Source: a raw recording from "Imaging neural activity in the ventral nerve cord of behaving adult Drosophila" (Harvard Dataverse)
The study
The authors open the dorsal thorax of adult flies to image the nerve cord and neck connective by two-photon microscopy while the tethered fly moves on an air-supported ball.

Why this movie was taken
It is one whole trial of many recording Moonwalker Descending Neurons, whose artificial activation was already known to make flies walk backwards but whose natural activity was unknown. Left: x-z cross-section of the neck connective (horizontal 0.145 µm/px; vertical is depth, scale unknown, spots elongated by the optics). Cyan is GCaMP6s (calcium), red is tdTomato (activity-independent), white is both. Spots are not individually identified and may include other axons; the fly's left and right are unrecorded. Each frame averages 2 scans, smoothed, without added motion correction, so tissue motion remains. Right: simultaneous infrared side view, scale unknown, one snapshot per frame; yellow is a computed tint marking pixels that moved. Single steps and walking direction are not resolved. 300 frames, 0.968 s apart, 0-289.5 s; behaviour video covers 1.0-289.5 s and is black before. No air puff detected; no control group.

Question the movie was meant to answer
Does the calcium signal in these axons change relative to tdTomato during the trial, and how do any changes relate in time to the fly's movements?

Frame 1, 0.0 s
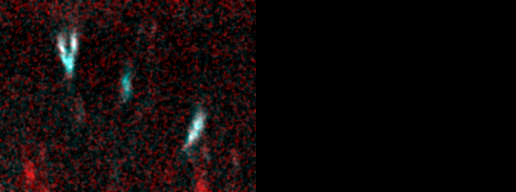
The neck connective carries the axons that link a fly's brain to its ventral nerve cord, and this section cuts across a few of them. From other work, Moonwalker Descending Neurons are two pairs of brain cells whose axons run through the neck to leg-control circuits, and forcing them to fire makes the fly walk backward. Spikes travelling down an axon open calcium channels, and the calcium that enters brightens GCaMP6s. This sensor is slow, so it reports bursts of firing smoothed over about a second or more, not single spikes. tdTomato ignores calcium, so a real change in activity should shift GCaMP relative to tdTomato, whereas tissue movement should tend to change both. The trial asks whether such shifts accompany the fly's own movements.

At the start, several labelled profiles stand out: a forked one that is probably two neighbouring axons, a small central one and a slanted one on the far side. GCaMP and tdTomato overlap in the fork's arms and the slanted profile, while GCaMP dominates the fork's base and the central profile. Two deeper patches show mainly tdTomato. These differences could reflect resting calcium or unequal expression, so one frame cannot tell active from quiet axons. Behaviour is not yet recorded.

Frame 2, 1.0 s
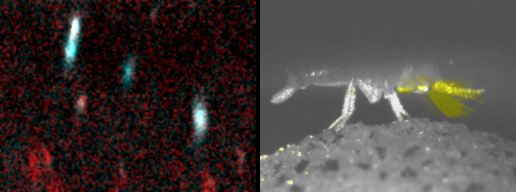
The fly is standing on its ball with the two visible supporting legs planted. The movement is concentrated at what is probably its head end, where the motion tint covers the head region and a limb, probably a foreleg, extended off the ball. This could be grooming or reaching. Most of the ball and the supporting legs carry only scattered tint, so there is little sign of vigorous walking.

In the connective, the tissue itself has moved: the main profiles shift toward the shallow side and the slanted one stands more upright. The fork has become a single rod, so my earlier reading of two neighbouring axons is doubtful; it may have been one axon displaced between the two averaged scans. A small profile in which tdTomato is prominent also stands out more clearly, probably brought into the section by the same shift. The central axon looks slightly dimmer in GCaMP, but with this much movement that is not evidence of lower calcium. No clear GCaMP change relative to tdTomato accompanies the limb movement yet.

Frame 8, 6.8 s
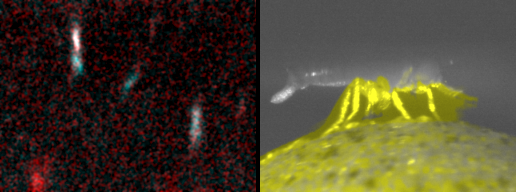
The fly has gone from moving its forelegs to sustained whole-body activity, most likely walking. By 1.9 s the forelegs have come down toward the ball while the other legs stay planted. From 2.9 s onward all the visible legs change position between snapshots and the ball turns under them, though the direction is not resolved.

The axons show no GCaMP rise at this onset. The rod and the far-side axon instead lose GCaMP over the next few seconds. At 6.8 s both are dimmer and tdTomato makes up more of what remains, while the central axon is also faint. That could mean that firing has fallen as the fly walks, with GCaMP6s decaying slowly. However, the connective is shifting, and the far-side axon loses some tdTomato too, so a changed section could explain part of it. The fork returned briefly at 4.8 s and then closed, which fits displacement between scans better than a stable pair of axons.

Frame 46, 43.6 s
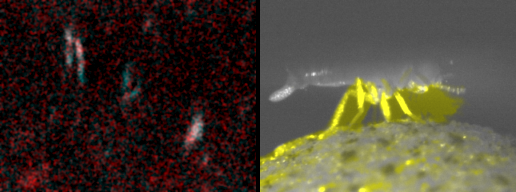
The rod and far-side axon regain calcium together just before the fly stops walking, then lose it over several seconds of foreleg movement. GCaMP relative to tdTomato is lowest at 7.7 s and about doubles by 9.7 s in both, while all the legs are still moving and the ball turns. At 12.6 s, when the forelegs are lifted and moving, possibly grooming, and the other legs stay mostly planted, GCaMP is still strong but already declining. By 17.4 s it has fallen to about a third of its peak while tdTomato persists, a shift that tissue movement alone explains poorly. Firing has probably fallen in both axons. The burst therefore came before the foreleg bout rather than with it. Both stay low as the fly stands nearly still at 19.4 and 25.2 s, whereas the central axon keeps its GCaMP at 19.4 s, so the decline is not shared by all.

Vigorous movement is back by 31.0 s without a clear GCaMP rise. A modest joint recovery peaks at 38.7-39.7 s as walking restarts after a short pause, and it has faded by 42.6 s. Low GCaMP at rest weakens my suggestion that walking itself lowers firing. At 43.6 s the rod and central axon both double, supporting displacement between scans.

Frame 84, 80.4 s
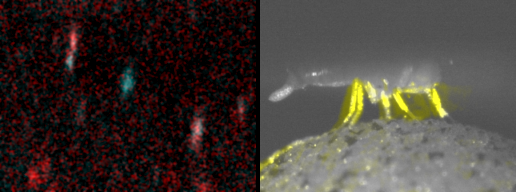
The rod and far-side axon fire together during continuous walking, then fall quiet while the fly keeps running. From 43.6 s GCaMP relative to tdTomato climbs in both and nearly doubles by 46.5-47.4 s, with all the legs in motion. By 49.4 s much of this calcium signal has gone, and by 53.2 s it is low in both although the ball is still turning fast, so firing has probably fallen several seconds before the stop seen by 62.0 s. The same gait-like activity thus goes with both high and low calcium. Renewed walking at 67.8 s brings no clear recovery.

At 74.6 s the forelegs move while the other legs stay planted, and calcium stays low in both axons, so foreleg movement is not enough to drive them. At 80.4 s several legs move but the ball turns little, and GCaMP is at most slightly higher in the far-side axon.

The central axon stays GCaMP-rich throughout. The rod's deep end repeatedly keeps more GCaMP than its shallow end, so it may contain two overlapping axons after all. Deep tdTomato patches are clearest in the quieter phases, so walking probably shifts or blurs the section.

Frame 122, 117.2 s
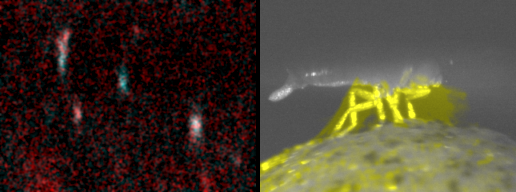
The rod and far-side axon, on opposite sides of the connective, show the clearest calcium rise so far, and it begins while the fly has stopped walking. GCaMP is low relative to tdTomato in both at 86.2 s during fast running. A brief, smaller joint rise at 89.1-90.0 s fades as the fly stops, and both are low again while mainly the forelegs move at 92.9 s and in running at 98.8 s.

From 100.7 s the fly stops, and by 101.6-103.6 s the ball rests and mainly the forelegs move. GCaMP in both axons then climbs to about twice its level at 98.8 s, and it jumps further at 104.6-105.5 s as the other legs and the ball start moving again. The central axon brightens little. Shared tissue motion explains this poorly, so both probably fired a burst. It straddles the switch from foreleg movement to walking, so it may accompany a change of action; a few backward steps are possible but unresolved. Most of the signal is lost by 108.4 s during fast running, consistent with the sensor's decay over seconds. A second joint rise at 113.3 s follows another brief slowing of the ball, and at 117.2 s both hold intermediate GCaMP in an active fly.

The joint rises would suit a left-right pair. Moonwalker neurons are reported to be electrically coupled in the brain and to fire synchronously (PMC13001486), so coupling as well as a common input could explain them; the identity of these axons is unproven.

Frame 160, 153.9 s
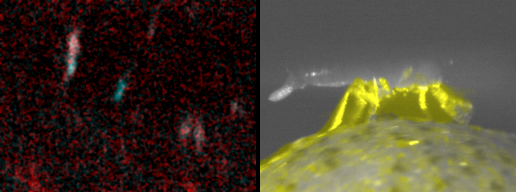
The rod and far-side axon fire together again, most strongly near 147-148 s. A first joint rise appears abruptly at 122.9 s while the fly walks, more than doubling in 2 s. It then declines slowly, through more walking and a pause that is almost motionless at 129.7 s, so standing still brings no burst here. Both axons become tdTomato-dominated by 134.6 s and stay so during running at 135.6 and 141.4 s, broken only by a short foreleg bout.

From 142.3 s the ball slows, and at 143.3 s it is briefly at rest with the fly standing. GCaMP has already doubled in both axons by then, and it keeps building over about 5 s of intermittent stepping, during which the legs shift but the ball turns only in short spells. At 147.1-148.1 s it reaches about five times the low level, while the central axon stays faint, so a general brightening or a shared shift cannot easily explain it. By 151.0 s more than half of this calcium signal has gone and the fly is running fast again. The gradual build suggests sustained or repeated firing rather than one burst.

As around 104 s, the large rise spans a break in running and a restart, which strengthens the idea of a shared descending command tied to a change of action, or a brief reversal. The rise at 122.9 s has no such break. Direction is unresolved, so backward walking remains a guess.

At 141.4 s both the rod and central axon double, again pointing to displacement between scans.

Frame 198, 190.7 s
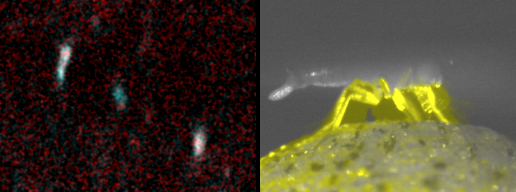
The rod and far-side axon hold high calcium together through a fully motionless stance. Both are tdTomato-dominated at 159.8 s, when the legs are still moving. GCaMP begins to rise at 163.6 s during the last steps, jumps at 164.6 s as the ball comes to rest, and then stays strong in both until about 171 s while the fly stands with all visible legs planted. Around 149-151 s the same signal halved in about 3 s, so a plateau of nearly 7 s is hard to explain as slow sensor decay. The axons probably kept firing during the stance itself, so leg movement need not accompany high calcium. Quiet phases without such a rise, as at 129.7 s, still argue against a simple code for rest.

GCaMP eases during a brief run from 172.3 s and keeps falling through the foreleg bout that follows, including at 178.2 s, to about a third of the plateau by 180.0 s. A second joint rise starts at 183.0 s as several legs shift with little ball movement. It is partial at 184.9 s and peaks near 188 s, when the fly is again almost still. It has dropped to an intermediate level by 190.7 s, after walking has resumed. Both rises therefore surround near-motionless stances, and both decline as the fly starts to walk. The central axon stays GCaMP-rich, without a comparable burst.

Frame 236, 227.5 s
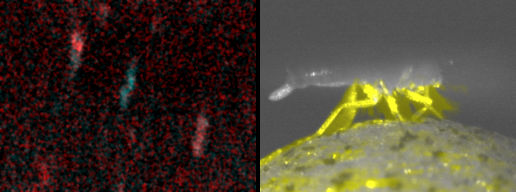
The rod and far-side axon now build calcium together while the fly walks, and keep it high through broken walking. GCaMP is at an intermediate level at 191.7 s, climbs in both as the legs step and the ball turns, and is strong by 196.6 s. It peaks between 200 and 203.3 s, when short runs alternate with stops: the ball is at rest at 199.4 s and again at 201.3-202.3 s, mostly with only the forelegs moving. The central axon changes little. Both axons have probably fired repeatedly through these switches. Starts, stops or changes of gait may matter more than walking or standing as such, but a particular walking direction also remains possible and is unresolved.

Calcium falls during fast running from 204 s and is low in both by 209.1 s, although the dimmed, smeared far-side axon has probably also moved. A second joint rise peaks near 213.0 s as the fly walks. It is still clear at 214.9 s, when the doubled rod keeps GCaMP toward the deep end of both copies, which supports displacement between scans, and it fades by 218.8 s in continued running.

At 221.7 s the fly stands almost still with both axons tdTomato-dominated, unlike the rest at 166.5 s. Renewed leg movement at 227.5 s brings no rise either, so neither rest nor movement alone predicts their firing.

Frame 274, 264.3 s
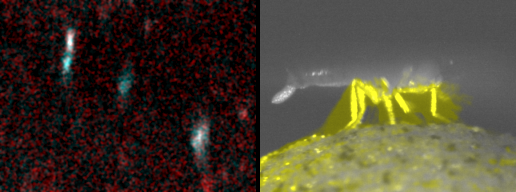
The rod and far-side axon stay low through fast running, then rise together twice, once in running and once as the fly slows. Both are tdTomato-dominated from 227.5 to 232.3 s while the ball mostly spins fast. Around 234-236 s the far-side axon gains more GCaMP than the rod, but tissue motion doubles it in part of this stretch, so whether the two uncoupled cannot be judged. Both are fairly low at 240.1 s.

A moderate joint rise follows during running. The rod's deep part gains GCaMP clearly at 245.9 s, when the far-side axon is smeared, and by 246.8-249.7 s both have about doubled their level at 242 s. The signal ebbs from 250.7 s, and it falls further while mainly the forelegs move from 251.7 s and the fly otherwise stands, until both are low by 257.5 s and at 258.5 s, when running has resumed.

The ball then slows while the legs keep shifting, and GCaMP triples in both axons between 258.5 and 262.3 s. It is still strong at 264.3 s, when the fly is walking again, and the central axon changes little, so a shared brightening or shift explains this poorly. A rise spanning a break in running recalls those at 104-106 and 143-148 s and revives the idea of a gait change or brief reversal. The rise during continuous running at 246.8 s and the high calcium at rest at 166.5 s show the link is not strict.

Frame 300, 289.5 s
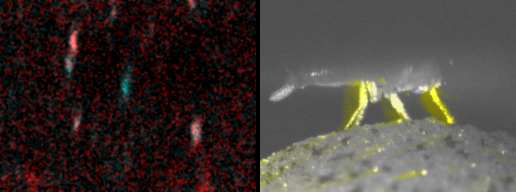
The rod and far-side axon hold their longest high-calcium state so far, then fall quiet together. GCaMP stays high in both from 264.3 to 280.8 s, through vigorous leg movement, a still stance and renewed stepping. It has one maximum at 270.1 s, as the ball pauses, and another at 279.8-280.8 s, after the legs have begun to step again. Between 273.0 and 276.9 s the fly stands in nearly the same pose on a resting ball, yet GCaMP declines only by about a tenth. Once the signal does fall, from 280.8 s, it loses about two thirds within 5 s. The axons therefore probably kept firing during the stance, as I suggested for the rest at 166.5 s, and slow calcium clearance alone is an unlikely explanation.

The fall begins as the fly stops stepping and switches to foreleg movement. By 285.6 s both axons are tdTomato-dominated, and they stay low as several legs move at 289.5 s. A deeper tdTomato-rich profile reappears, so the section also shifted, but the central axon keeps its GCaMP.

Across this trial the two axons change almost in lockstep relative to tdTomato (correlation about 0.9). Calcium spans the same range whether the ball turns or rests, so walking or standing does not predict it. Foreleg bouts more often accompany a decline than a rise, but the climb at 100.7-103.6 s shows that this is not a rule. Backward walking remains untested because direction is unresolved.

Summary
Descending axons in the neck connective carry commands from the fly's brain to leg circuits in the nerve cord. Their spikes admit calcium, which GCaMP6s reports over seconds, while tdTomato helps separate activity from tissue motion. In this trial the fly alternated between vigorous leg movement, foreleg movement and standing. Two axon profiles on opposite sides of the connective, the rod and the far-side one, changed GCaMP relative to tdTomato almost in lockstep (correlation 0.92), by roughly three- to fivefold. They rose together at about 9.7, 46.5-47.4, 104.6-106, 113.3, 122.9, 143-149, 164.6-171, 185-190, 196-206, 213 and 262-282 s, with smaller rises near 39, 89-90 and 247-250 s. They were low during fast running at 86.2, 141.4 and 258.5 s, and at 285.6-289.5 s. The central profile stayed GCaMP-rich and did not follow them. The pair therefore probably shares an input, or is electrically coupled, as reported for Moonwalker neurons (PMC13001486). Their identity as Moonwalker neurons is likely but unproven.

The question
Partly answered. Calcium does change relative to tdTomato: both axons were tdTomato-dominated at 141.4 s, GCaMP-rich at 147-148 s and less than half as high by 151 s, while the central profile did not follow. The relation to movement is loose. Over the whole trial calcium did not correlate with ball movement, and its range was similar in walking and standing. Several large rises, at 101-106, 143-148, 164 and 259-262 s, began around a slowing, stop or restart, yet those at 46.5, 122.9 and 247 s came during walking. Calcium was high during rest at 164.6-171 and 273.0-276.9 s, but low during rest at 19.4, 62.0 and 221.7 s. It usually fell during foreleg bouts, with an exception at 100.7-103.6 s. With unresolved walking direction, a slow sensor and one trial, neither backward walking nor cause can be judged.

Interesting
First, the rod and far-side axons rise and fall together. They may be a left-right pair driven by a common brain command, synchronised by gap junctions between the Moonwalker cell bodies and neurites in the brain, or both. Two matching axons are equally locked in another trial of this fly and in one trial of another fly (correlations 0.94 and 0.97), so I am confident of the joint changes, less so of the cause. Tracing each axon, and imaging the pair after removing the gap-junction protein, would separate these.

Second, calcium stayed high for nearly 7 s of stillness from 164.6 s, and from 262 to 282 s through walking, a still stance and renewed stepping. Elsewhere it fell by half in 2-4 s, so slow clearance explains this poorly. The neurons might hold a persistent state, such as readiness to change gait or direction, rather than command each step. Confidence is moderate. Voltage recording or a faster sensor, with ball rotation and leg tracking, would test it.

Third, the central profile keeps a high GCaMP-to-tdTomato ratio throughout, with very little tdTomato. It could be a tonically active axon, or simply express little tdTomato. I cannot choose between these. Silencing its spikes while imaging should lower GCaMP only if it is active, and single-cell labelling would identify it.

